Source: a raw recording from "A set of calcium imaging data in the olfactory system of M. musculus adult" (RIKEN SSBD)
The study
The authors use in vivo two-photon GCaMP imaging at several levels of the adult mouse olfactory system and compare activity during nasal airflow with activity during odors at several dilutions.

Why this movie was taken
It is one recording of many in an odor series, not chosen for what it shows, so it may be uneventful. The mouse is living and tracheotomized, with artificial sniffing, one cycle per 0.6 s (inferred). GCaMP3 reports calcium in mitral/tufted cells of the olfactory bulb (dendrites in glomeruli, inferred). The odor is "Hex" (hexanoic acid or hexanal, 1:100, read from the file label), given for 12 s. Stimulus times were not recorded; onset at about 55 s is inferred from signal timing in sampled trials of the series. Both panels show the same 429 x 24 µm strip, 0.66 µm per pixel, enlarged 3x. Top: fluorescence, fixed contrast, gamma 0.8, lightly smoothed. Bottom: dF/F against the mean of 48-53 s (4 µm blur, detector offset not subtracted): black no change, red +30%, yellow +80%, white +150% or more, blue -25%, cyan -50%. There are 264 frames, 0.106 s apart, each the mean of 3 scans, covering 48.0-75.8 s of an 81 s recording. Motion and bleaching are not corrected; no breathing trace is available.

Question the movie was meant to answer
Does calcium in this strip change around the odor exposure, and if so where, when and in which direction?

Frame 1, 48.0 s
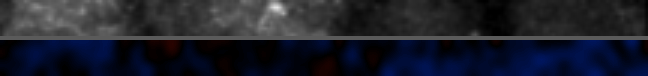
The strip probably crosses several glomeruli of the olfactory bulb, the neuropil balls where axons from olfactory sensory neurons sharing one receptor type contact the apical tufts of mitral and tufted cells. GCaMP3 in those mitral/tufted cells reports calcium entering as their dendrites are excited by glutamate and fire. Periglomerular and other inhibitory interneurons, unlabelled here, restrain both the sensory terminals and the dendrites, so an odor can raise calcium in some glomeruli and lower it in others. Airflow alone can also drive the circuit, because in other work many sensory neurons respond to mechanical pressure; artificial sniffing would deliver that drive every 0.6 s. The experiment asks how hexanoic acid or hexanal, expected at about 55 s, changes this ongoing activity.

The bulb is now in its pre-odor state. Two patches of brighter, mottled neuropil, probably tufts of separate glomeruli, are divided from dimmer patches by darker gaps; resting brightness reflects indicator level and dendrite density as well as calcium. Calcium signal sits slightly below the baseline mean in the outer patches, with only small, weak rises in between. This could be one phase of the sniff cycle, but a single frame cannot separate that from noise or slight tissue movement.

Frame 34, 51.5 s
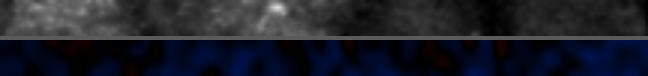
The mitral/tufted dendrites stay at their resting level, with no sustained calcium change in any presumed glomerulus before the expected odor, but all tufts carry a faint rhythm. Signal rises and falls by only about 2-3% roughly every 0.6 s, the artificial sniff cycle; the rise filling the brightest outer patch near 49.6 s is one of these beats. Airflow probably drives it, because in other work rhythmic air movement locks sensory neurons to the sniff even without odor (PMC7378796). The dark gaps ripple too, so scattered light or slight focal movement with each sniff could also contribute.

One beat stands out: near 51.2 s the dim inner tuft alone rises about 6% for some 0.2 s, at the sniff phase where its weaker beats occur. A slightly stronger volley from that glomerulus's own sensory axons is possible, but it is small and single.

The mottled tufts and the bright, branched process, probably a dendrite, keep their shape and place, which argues against large tissue movement. If airflow drives these cells, its effect is already part of this baseline, and an odor response would have to exceed it.

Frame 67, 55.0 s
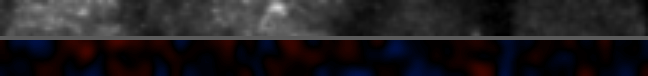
The mitral/tufted dendrites are still at baseline: at 55.0 s, the inferred odor onset, no presumed glomerulus shows a sustained calcium change, and the weak sniff-period ripple simply continues. Either odor has not reached the sensory neurons, or its signal has not yet crossed their synapses and built up enough dendritic calcium for GCaMP3 to report.

The two outer patches ripple closely together, by no more than about 5% either way. Both crest near 51.9 s, crest more weakly near 52.4 s, and sit lowest near 53.4 s before rising again; the dim inner tuft crests slightly earlier in each cycle. Tufts of separate glomeruli could move together if each sniff drives their sensory axons mechanically. Slight focal movement with each sniff could do the same, especially where resting fluorescence is dim, and without a breathing trace the two cannot be separated. The swings recur with each cycle without building up, so they belong to the baseline.

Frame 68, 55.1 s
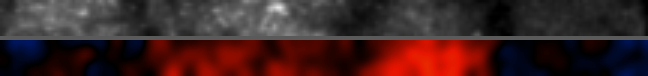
Mitral/tufted dendrites in the two inner patches have just become excited, the first change to stand clear of the baseline flicker. Within one 0.1 s frame, GCaMP3 signal rises by about 30% or slightly more across the dim inner tuft and more weakly and patchily across the brighter inner one. Both outer patches stay near baseline, and the strongest rise ends at the dark gap bordering the far outer patch, as expected if separate glomeruli receive different receptor inputs.

So abrupt a rise across a whole tuft suggests synchronous glutamate release from many converging sensory axons, probably with dendritic spikes spreading calcium entry through sister cells. Because transduction takes time, odor probably reached the nose slightly before this frame, in keeping with the inferred onset. The bright process holds its place, so lateral movement is an unlikely cause; a focal shift or a strong airflow-driven event remains possible until the rise persists or recurs with sniffs.

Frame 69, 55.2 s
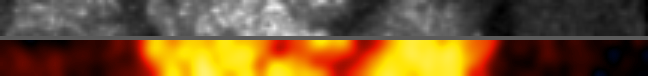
Mitral/tufted dendrites in both inner tufts are now strongly excited. In one further 0.1 s frame, their GCaMP3 signal climbs to about 80-90% above baseline, nearly evenly across most of each tuft. The brighter tuft, weaker a frame ago, has caught up with the dim one, so its input or calcium entry probably began slightly later or built more slowly. The rise takes a fraction of a sniff and dwarfs the earlier baseline fluctuations, so a volley of odor-driven sensory input probably triggered dendritic firing, with calcium itself rising even faster than this indicator shows.

The response falls off sharply at the dark gaps bordering both outer patches. The near outer patch has just left its baseline range, at about 8%, while the far one is still within it. That restriction fits glomerulus-specific receptor input and makes a focal shift unlikely. The area around the bright process and the dark gap between the inner tufts rise less; signal in the gap may come from crossing dendrites or out-of-focus light.

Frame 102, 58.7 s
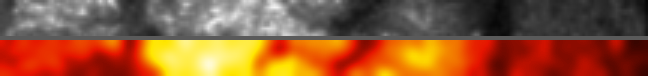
Both inner tufts respond strongly to the presumed odor, but each sniff shapes them differently. Calcium in the brighter tuft pulses from the first cycles: about every 0.6 s it climbs to 150% above baseline or more and falls back, with troughs deepening from about 130% to 100%. Its sensory axons probably release glutamate anew with each sniff. The dim tuft instead stays above 150% almost without a break until about 56.8 s, then begins to pulse on a falling level, its crests dropping to about 100% and its trough to about 60% at 58.7 s. Both tufts are in a sniff trough at 58.7 s, so the brighter one's low value there is not a loss of response.

Sensory adaptation or presynaptic inhibition could weaken the dim tuft's drive. In other work, stronger odor often makes glomerular glutamate release adapt across sniffs (PMC8059884).

The near outer patch joins within about 0.2 s, pulses with the sniffs, peaks near 60% at 56.7 s and has since lost over half. The far patch rises more slowly, peaks near 40% at 56.9 s and has fallen to about 20%. Weaker receptor input is likely, but the dark gaps rose too, so out-of-focus dendrites may contribute.

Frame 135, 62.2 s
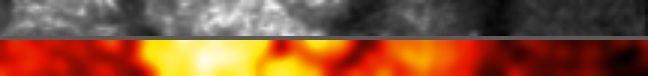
Mitral/tufted dendrites now split into sustained and adapting groups, and sniff-timed pulses run through most of them while odor is presumably still present. The brighter inner tuft crests near 145% above baseline every 0.6 s and falls to about 90-105% between crests, almost unchanged over this stretch, so its sensory axons probably keep releasing glutamate with each sniff. The dim inner tuft keeps the same beat on a sinking level: crests fall from about 85% to 65% and troughs from about 50% to 35%. The near outer patch pulses between about 15% and 35%. The far outer patch sinks to just above 10% with no clear sniff beat.

Odor delivery shared by all glomeruli cannot alone explain these different courses. Receptor adaptation or presynaptic inhibition probably weakens some inputs more than others; in other work, mitral/tufted calcium closely follows its own glomerulus's glutamate signal, whether adapting or sustained (PMC8059884). The sniff period fits renewed sensory input, and the tissue does not slide sideways with the beat, though focal movement could enlarge the swings. Bleaching could exaggerate the far patch's decline, but not the separate courses of the two inner tufts.

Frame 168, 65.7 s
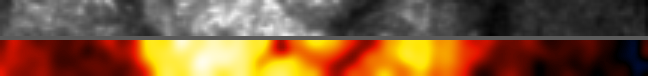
The two inner tufts keep answering every sniff late in the presumed odor period, at levels that have nearly settled. Calcium in the dim tuft swings between about 30-35% and 60-70% above baseline each 0.6 s, its core somewhat higher, and its average over whole cycles stays close to 50%. The early decline has therefore levelled off, as expected if adaptation or inhibition of its input has reached a balance with the odor drive. The brighter tuft swings between about 80% and 135%, and its average slips only slowly, from about 120% to 105%, so its sensory axons are still strongly driven.

Both outer patches continue to fade. The near one still pulses with the sniffs, but its average falls from about 20% to 10% right across the patch; the far one sinks to about 5%, with its far edge at baseline. Weakening sensory input is the simplest explanation, and inhibition recruited by the active glomeruli could add to it. Bleaching could deepen these small declines, but it cannot produce the sniff-timed swings.

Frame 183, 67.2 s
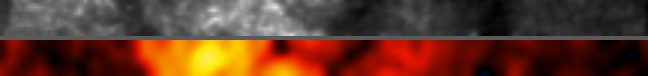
Mitral/tufted dendrites in both inner tufts keep pulsing together, probably driven by each sniff, until the last beat fails to hold. Calcium in the dim tuft crests near 70% above baseline at 66.2 and 66.8 s, with troughs near 30-35% between, and the brighter tuft swings between about 75% and 130% in step. The crests come 0.6 s apart, the artificial sniff cycle, so each sniff probably renews sensory glutamate release. After the 66.8 s crest, the dim tuft drops to about 20% and the brighter one to about 70% by 67.2 s, below all their earlier troughs.

The falls are quick for GCaMP3, and a small bright spot beside the far dark gap looks crisper in the troughs, so focal movement with each sniff may enlarge the swings, although the tissue does not shift sideways. The near outer patch pulses weakly up to nearly 20%; the far one stays near baseline. The last trough comes around when a 12 s odor would end, but one trough cannot establish offset.

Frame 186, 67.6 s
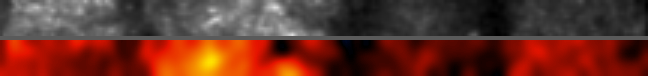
Both inner glomeruli now miss a beat, probably because the odor is ending. The sniff rhythm called for another crest near 67.3-67.4 s, but mitral/tufted dendrites of the brighter inner tuft only pause at about 70% above baseline and then sink to about 50%, with the core near 70%. The dim tuft falls without a pause from about 20% to 10%. Their sensory axons have probably lost odor drive, and the timing, about 12 s after the response began, fits offset better than the single deep trough did.

Over the same frames, both outer patches climb from about 7% to 20%. For the near patch this is the size of its recent sniff pulses, slightly late. For the far patch it is unusual, because it had shown almost no sniff beat since the odor response began; repeat recordings of this strip show a similar brief far-patch rise at this stage, so it is tied to the stimulus sequence. Relief from inhibition, returning airflow-driven input or a brief off-response could explain it, as could tissue tilt when the flow is switched. The rise must outlast a sniff to count as a lasting event.

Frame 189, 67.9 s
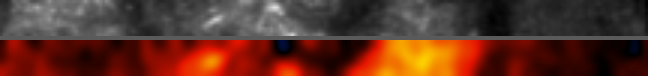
Mitral/tufted dendrites of the dim inner tuft have fired again, abruptly and without the brighter tuft. Calcium in the dim tuft reaches its lowest point, about 10% above baseline, at 67.7 s, edges up to about 15% by 67.8 s, then jumps to about 60% in the next 0.1 s, higher in the core, across most of the tuft and up to the dark gap. The brighter tuft keeps falling to about 30%, with its core near 50%. The bright process and small spot hold their shape, so movement is an unlikely main cause.

A synchronous glutamate volley from the dim tuft's own sensory axons is likely, arriving at the second sniff after its last crest, with one beat missed. Lingering odor, release from inhibition or an off-response could each explain it. The brighter tuft's decline fits odor loss, but this burst weakens the case that drive had ended in both.

Both outer patches drop back to about 10% or less, so their rise was a single brief beat, not a lasting change.

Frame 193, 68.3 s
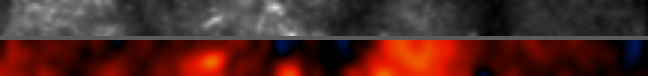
The dim inner tuft's burst has crested and is already collapsing, with the speed of the single sniff pulses seen during odor. Calcium in its mitral/tufted dendrites reaches about 75% above baseline at 68.0 s, nearer 85% in the core, then falls to about 35-40% by 68.3 s, with the margin beside the far dark gap dropping to about 10-15%. Sensory glutamate release has probably stopped for this cycle, and dendrites are extruding calcium; GCaMP3's own slow unbinding may lengthen this tail. Whether the next sniff triggers another burst will test repeated drive against a single rebound.

The brighter tuft does not join in. Most of it stays near 20-30%, while a core at about 40-50% overlaps a short bright process, perhaps a dendrite still holding calcium. A small dip paired with a rise at the branched process hints at slight displacement since baseline, but this pair barely changes, so it cannot explain the burst. Both outer patches remain at about 10% or less.

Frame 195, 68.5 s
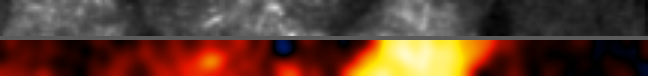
The dim inner tuft fires again about 0.6 s after its last burst, one artificial sniff cycle later, so its sensory axons are probably still being driven by each sniff. Calcium in its mitral/tufted dendrites edges from about 35-40% to 50-60% above baseline, then jumps past 100% within the next 0.1 s, with a fine V-shaped process, probably dendritic, standing out inside the tuft. The recurrence argues against a single rebound. Lingering odor fits, as does airflow input amplified by release from inhibition.

Part of the higher level comes from building on calcium, or calcium-bound GCaMP3, left from the last burst. The step itself is also somewhat larger, about 75 points against about 65 for the whole previous burst, so the volley or the dendrites' response to it has probably strengthened.

The brighter tuft stays near 20-30%, its core just below 50%, and both outer patches remain near baseline. Because the rise stops at the far dark gap, glomerulus-specific input explains it better than tissue movement.

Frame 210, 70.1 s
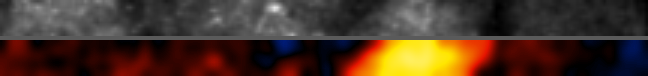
Mitral/tufted dendrites of the dim inner tuft now give a strong pulse with every sniff, while the brighter tuft returns toward rest. Calcium in the dim tuft crests at about 125%, 135% and 140% above baseline at 68.6, 69.1 and 69.8 s, with the core passing the 150% limit, and the troughs between climb from about 70% to nearly 85%. Sniff-timed volleys probably arrive before calcium and GCaMP3 recover, so they sum, and the pulses are about twice as large as this tuft's late pulses during odor.

The brighter tuft falls to about 10%, and its core from just below 50% to 15%, with weak crests in step with the dim tuft's pulses, so airflow or residual odor may still reach it faintly. Odor simply clearing from the nose should weaken both tufts, so the dim tuft's gain points to an off-response: its sensory terminals or dendrites may be released from inhibition, or its receptor neurons may recover as concentration falls. High-affinity receptors still sensing residual odor remain possible.

The outer patches stay near baseline. The far patch's edge is slightly low, which could be inhibition, but bleaching or drift is as likely.

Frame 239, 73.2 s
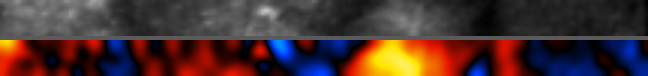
Mitral/tufted dendrites of the dim inner tuft keep firing long after the presumed odor offset, one pulse per 0.6 s sniff, while the brighter tuft shows only weak pulses below about 20%. Calcium in the dim tuft crests at about 140% above baseline at 70.4 s and still near 127% at 72.8 s, its core at or near the 150% limit, with troughs slipping from about 85% to 70%. The train is thus strong and only slowly weakening, which favours an off-response or slowly clearing odor over decaying indicator signal, because a decay could not rise again with each sniff.

At 73.2 s the tissue itself moves: the bright process and the near outer patch shift together by about 7 µm, perhaps with a body movement. The paired rises and dips across the strip, and the apparent loss at the dim tuft's margin, are therefore mostly displacement rather than new excitation or inhibition. The far patch's edge was already slightly low before this, for which inhibition, bleaching and drift all remain possible.

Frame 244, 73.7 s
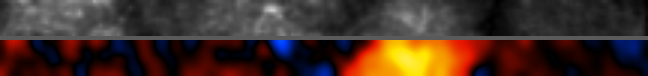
Mitral/tufted dendrites of the dim inner tuft produce another brief calcium pulse, about 6 s after the presumed odor offset. GCaMP3 signal climbs from about 80% above baseline to nearly 150% in the core by 73.4 s, holds for about 0.1 s, then falls to about 80% by 73.7 s. A single sniff-timed glutamate volley on top of residual calcium is the likeliest cause, so this glomerulus's drive probably persists.

The tissue slides back toward its resting place between 73.2 and 73.4 s, which explains why displacement pairs weaken and why some of the rise, especially at the margin beside the far dark gap, is realignment. The later fall happens while the bright process and the tuft's V-shaped process hold still, so much of it should be real calcium decline, barring a focal shift.

The brighter tuft stays near 10-15%. The far patch returns from slightly low to about 10% above baseline around 73.5 s, too small a change to separate lifted inhibition from focus or noise.

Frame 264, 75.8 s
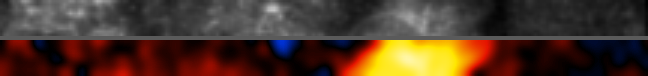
Mitral/tufted dendrites of the dim inner tuft are still pulsing at the sniff rhythm nearly 9 s after the presumed odor offset, though less strongly. Their calcium crests at about 105%, 95% and 105% above baseline at 74.0, 74.6 and 75.2 s, 15-20 points more in the core, falls to 50-60% at 74.3, 75.0 and 75.6 s, and is climbing again at 75.8 s. The bright process stays within about 1 µm of where the earlier movement left it, so sniff-timed glutamate release is more likely than sideways movement, though focal movement could enlarge the swings. The troughs stay high, probably because calcium and GCaMP3 do not recover between volleys. The lower crests suggest that the drive, or the raised gain, is slowly fading.

Before odor, the same airflow moved this tuft by only a few percent. Either odor lingers on sensitive receptors, or an off-response has raised the tuft's gain; this strip cannot say which. Repeat recordings of the strip show the same long train in this tuft, so it is not a chance burst. The brighter tuft, excited mainly during odor, stays below about 10%. The outer patches hover around baseline, and no glomerulus shows convincing sustained suppression.

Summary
Sensory axons sharing one receptor type excite mitral/tufted dendrites within a glomerulus, while local interneurons, unlabelled here, restrain both. GCaMP3 reports the resulting dendritic calcium. From 48.0 to 55.0 s, dendrites in four presumed glomerular tufts showed only a 2-3% ripple at about 0.6 s, the artificial sniff cycle. At 55.1-55.2 s both inner tufts became excited almost together, reaching about 150% above baseline by 55.4 s; the outer patches followed within about one sniff, peaking near 60% and 40%. During presumed odor, both inner tufts and the near outer patch pulsed with every sniff. The brighter inner tuft stayed strongly active throughout, the dim one fell within about 5 s to a steady average near 50%, and the outer patches faded. Near 67.3 s both inner tufts missed a beat. The brighter tuft then fell below 20%, whereas the dim tuft, after dropping to about 10%, restarted at 67.9 s and pulsed each sniff to the end, with crests up to about 140%. Volleys probably summed because calcium and indicator recovered incompletely between sniffs.

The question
Largely answered. Calcium clearly changes around the presumed odor exposure, and the convincing changes are increases. The quiet tufts at 48.0 and 55.0 s, against both inner tufts at 55.2 s, show when and where the response begins. The frames at 67.2, 68.5 and 75.8 s show the brighter tuft declining while the dim tuft becomes strongly active. Three repeat recordings of the same strip show the same onset, missed beat and late train in the dim tuft, so the sequence is tied to the stimulus rather than chance. No glomerulus shows convincing sustained suppression. The weaker outer rises could include out-of-focus signal or focal shift. Onset was inferred from similar signals, so odor latency and offset cannot be established independently. The steady 0.6 s period strongly suggests sniff locking, but without a breathing trace or blank control the phase, and the parts played by odor and airflow, stay unproven.

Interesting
1. The dim inner tuft is more strongly driven after presumed offset than late in the odor, and still crests near 100% at 75.2 s. This could be an off-response, released inhibition, receptor neurons recovering as concentration falls, or residual odor on sensitive receptors. I am confident in the activity but not its cause. Recorded valve times, an odor-concentration sensor, longer trials and sensory-axon calcium imaging would separate these.

2. During the same sniffs the dim tuft adapts sharply and the brighter one hardly does. In other work, mitral/tufted calcium follows its glomerulus's glutamate input, which often adapts more at higher concentration (PMC8059884), so a sensitive receptor driven too hard is a reasonable guess. Confidence is high in the difference, moderate in the cause. A dilution series with glutamate imaging, and GABA-B receptors blocked locally, would test receptor adaptation against presynaptic inhibition.

3. The outer patches respond more weakly; the far patch rises more slowly, shows almost no sniff pulsing during odor, yet rises once when the inner tufts miss their beat. Lower-affinity receptors or lateral inhibition could explain this; confidence is low because the dark gaps also rose. Volumetric imaging and neuropil correction would test whether these are true glomerular responses.

